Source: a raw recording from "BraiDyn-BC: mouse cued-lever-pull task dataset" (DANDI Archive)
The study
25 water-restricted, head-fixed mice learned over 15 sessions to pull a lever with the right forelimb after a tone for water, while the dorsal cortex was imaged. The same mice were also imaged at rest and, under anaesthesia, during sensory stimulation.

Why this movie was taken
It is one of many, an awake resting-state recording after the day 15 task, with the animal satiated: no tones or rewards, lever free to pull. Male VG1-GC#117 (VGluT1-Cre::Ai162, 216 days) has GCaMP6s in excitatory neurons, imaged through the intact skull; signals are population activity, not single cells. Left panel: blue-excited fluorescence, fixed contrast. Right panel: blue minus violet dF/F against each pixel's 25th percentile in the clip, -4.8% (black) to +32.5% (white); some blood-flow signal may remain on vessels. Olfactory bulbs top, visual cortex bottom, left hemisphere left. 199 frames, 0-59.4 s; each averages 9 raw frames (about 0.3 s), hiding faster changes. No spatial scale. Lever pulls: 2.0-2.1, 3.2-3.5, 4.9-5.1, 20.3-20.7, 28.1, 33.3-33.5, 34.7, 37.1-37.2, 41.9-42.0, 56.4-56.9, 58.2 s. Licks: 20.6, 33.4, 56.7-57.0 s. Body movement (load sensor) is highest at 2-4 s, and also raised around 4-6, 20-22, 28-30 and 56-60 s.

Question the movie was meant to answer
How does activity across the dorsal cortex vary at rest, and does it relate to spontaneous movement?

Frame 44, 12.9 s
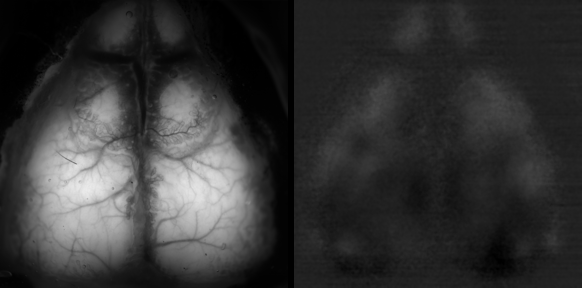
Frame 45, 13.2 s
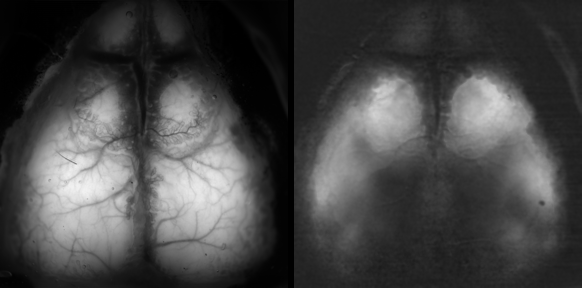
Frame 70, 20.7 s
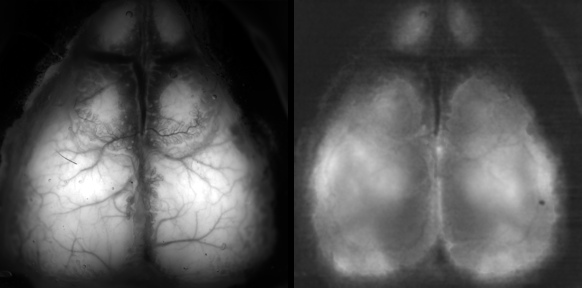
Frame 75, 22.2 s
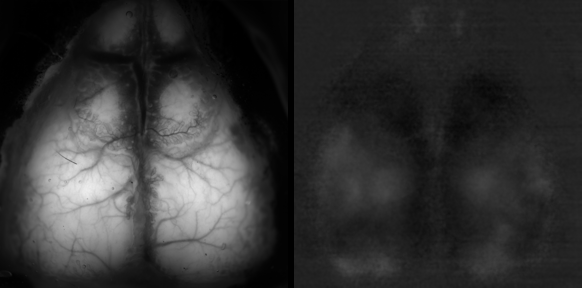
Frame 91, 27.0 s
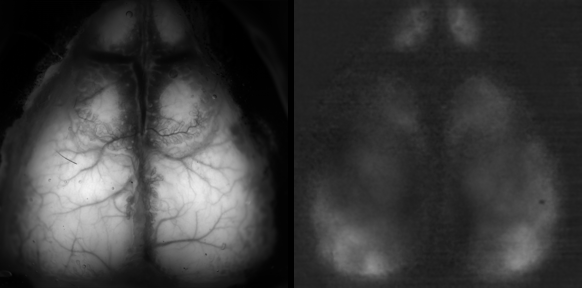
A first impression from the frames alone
Frontal-lateral states are repeatedly followed by a visual-posterior state about 1-2 s later. Seen in the frames and notes: frontal-lateral activity at about 10.5, 13.2, 16.8, 25.8, 44.4 and 52.2 s is followed by visual or posterior activity at about 11.7, 14.4, 17.4-18.6, 26.4-27.0, 45.6-46.2 and 53.4 s, often while frontal cortex falls. The notes say there is no fixed order because 46.2 s (posterior) precedes 46.5 s (frontal), but that posterior burst itself follows the 44.4 s frontal burst. Inference: resting cortex may run a directed front-to-back cycle, as a travelling or metastable sequence, rather than two independent alternating networks. The pattern was found by eye, and visual patches are common, so chance pairing is a real risk.

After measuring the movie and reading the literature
Visual after frontal activity: weak, inconsistent order
In one minute of rest in one mouse, five of six bouts of front-and-side cortex activity were followed within about two seconds by visual cortex activity, but this step-by-step pattern appeared in none of five other recordings and a test for its direction was inconclusive.

The claim's main test came out against it: the frontal-state-then-visual-state sequence repeated in 0 of 5 other movies, and its direction in this clip is not significant (p=0.06 to 0.15 over five thresholds). Pupil and face video, needed to separate arousal, are not in the clip.

What is seen is real. Frontal cortex reaches 20% at 13.2 s and visual cortex 26% at 14.4 s, when frontal cortex is back at 4%; frontal cortex rises at 44.4 s with visual cortex below baseline, and visual cortex reaches 29% at 46.2 s. Five of six frontal-dominated states precede a visual one; two follow one. But strict onsets pair in only 2 of 10 cases, both regions fire together at 50.7 s, and the 46.2 s visual burst precedes a larger frontal burst.

Display and averaging do not make the order. Raw fluorescence agrees with the corrected trace, the image barely moves, and 0.3 s averaging cannot create a 1.2 s separation, although it hides faster order. Percentile baselining scales each pixel without shifting time. The one-minute excerpt is a limit: it gives six events, asymmetry falls from 0.46 to 0.14 between halves, and per-clip power is 5 to 23%.

Across six movies from four mice, visual cortex lags frontal-lateral cortex in quiet frames (pooled p=0.008 two-sided), and the lag rises smoothly along the lateral edge in 4 of 6. This leans on one task movie: without rec_16131124 two-sided p is 0.077, and correcting each region for its own decay then leaves nothing (0.023, p=0.16 one-sided). The two other resting clips alone give p=0.10 to 0.16. Zero lag dominates in all three resting movies.

Arousal remains open. The source says visual cortex and bulb follow pupil dilation around pulls, and the bulb lags frontal cortex in this clip; yet the pooled visual lag survives removing the bulb.

I found no resting-order analysis in the source passages read. The nearest paper opened, PMC6284571, describes area sets co-activating at different phases of global waves; PMC10991327 describes sensorimotor waves in awake mice. At most this order and its delay would be new, and neither is established. A directed front-to-back cycle is untested as a mechanism and not supported as a rule.

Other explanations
1. Movement or arousal sequence: a twitch or arousal change with frontal activity first and pupil- or sniff-linked visual and bulb activity later. For: the source text says OB, RSPagl and VISp closely match pupil dilation around pulls while MOs recovers quickly; in this clip the bulb lags frontal cortex by 0.6-0.9 s, r 0.41-0.44. Against: pooled bulb lag in the two other resting clips is -0.04, p=0.56-0.62, and the visual lag survives regressing out the bulb. Pupil and face video are not in the clip; load is in 2 s bins. About 0.4, compatible with a real lag.
2. Chance pairing of frequent events, picked by eye. For: 2 of 10 strict onsets, direction p 0.06-0.15, no sequence in 0 of 5 others. Against: pooled raw asymmetry. About 0.35 for the six pairs.
3. Slower decay in visual cortex (lag-1 autocorrelation 0.84 against 0.77). For: own-decay correction cuts this clip from 0.28 to 0.09 and the pool from 0.298 to 0.083. Against: separate peaks at 13.2/14.4 and 44.4/46.2 s, and this clip keeps one-sided p=0.03. About 0.35 as a large contributor to the pooled lag.
4. Motion, projection or averaging. About 0.05; residual blood flow could still shape the undershoots.
5. Two alternating networks without order. Not excluded in this clip.

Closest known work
NEAREST: PMC6284571 (opened; commentary on Matsui et al. 2016 PNAS, original not opened). Same: in mouse GCaMP imaging, different sets of cortical areas co-activate at different phases of globally propagating waves. Differs: the text points to an anaesthetised preparation; no frontal-lateral-then-visual order at about 1 s in the passages read. Left as new: at most that particular order and delay in awake quiet mice, which is not established here.
PMC10991327 (opened). Same: standing and travelling waves in awake through-bone calcium imaging, the leading one likened to a human somato-motor-visual pattern. Differs: complex PCA over cell types; this directed lag not found in the passages read.
PMC10592480 (opened). Same: resting anterior lateral frontal cortex fluctuates strongly and is less synchronised with posterior cortex. Differs: zero-lag correlations, random phase.
PMC8385384 (opened). Wave flow maps, including spread to sensorimotor then frontal cortex: another direction and data.
PMC5401891 (not opened, abstract): slow-wave motifs from anaesthesia towards waking.

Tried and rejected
Tests the claim needs: (a) repeat of the sequence in other movies: run, 0 of 5; (b) time-direction null: run, p=0.06-0.15 here; (c) decay correction and leave-one-movie-out: run, pooled lag falls to 0.023, p=0.16, without rec_16131124; (d) pupil, face and full-rate 10-minute data: cannot be run here.
Other results: onset pairing, no significant excess in any clip; global removal, this clip p=0.024, pool 0.064; masking large visual bursts, 0.18, p=0.22; stricter quiet, 0.31, p=0.11. The circular-shift null for state counts (p=0.00) was too lenient because it breaks the exclusivity of the two states; replaced in a check. The lag centroid in a check used an asymmetric window that favoured positive lags; redone in a check, five of six became four of six. My earlier report said zero-lag coupling was as large or larger in four of six clips; it is three of six. Exploratory p values, no correction for multiple tests.

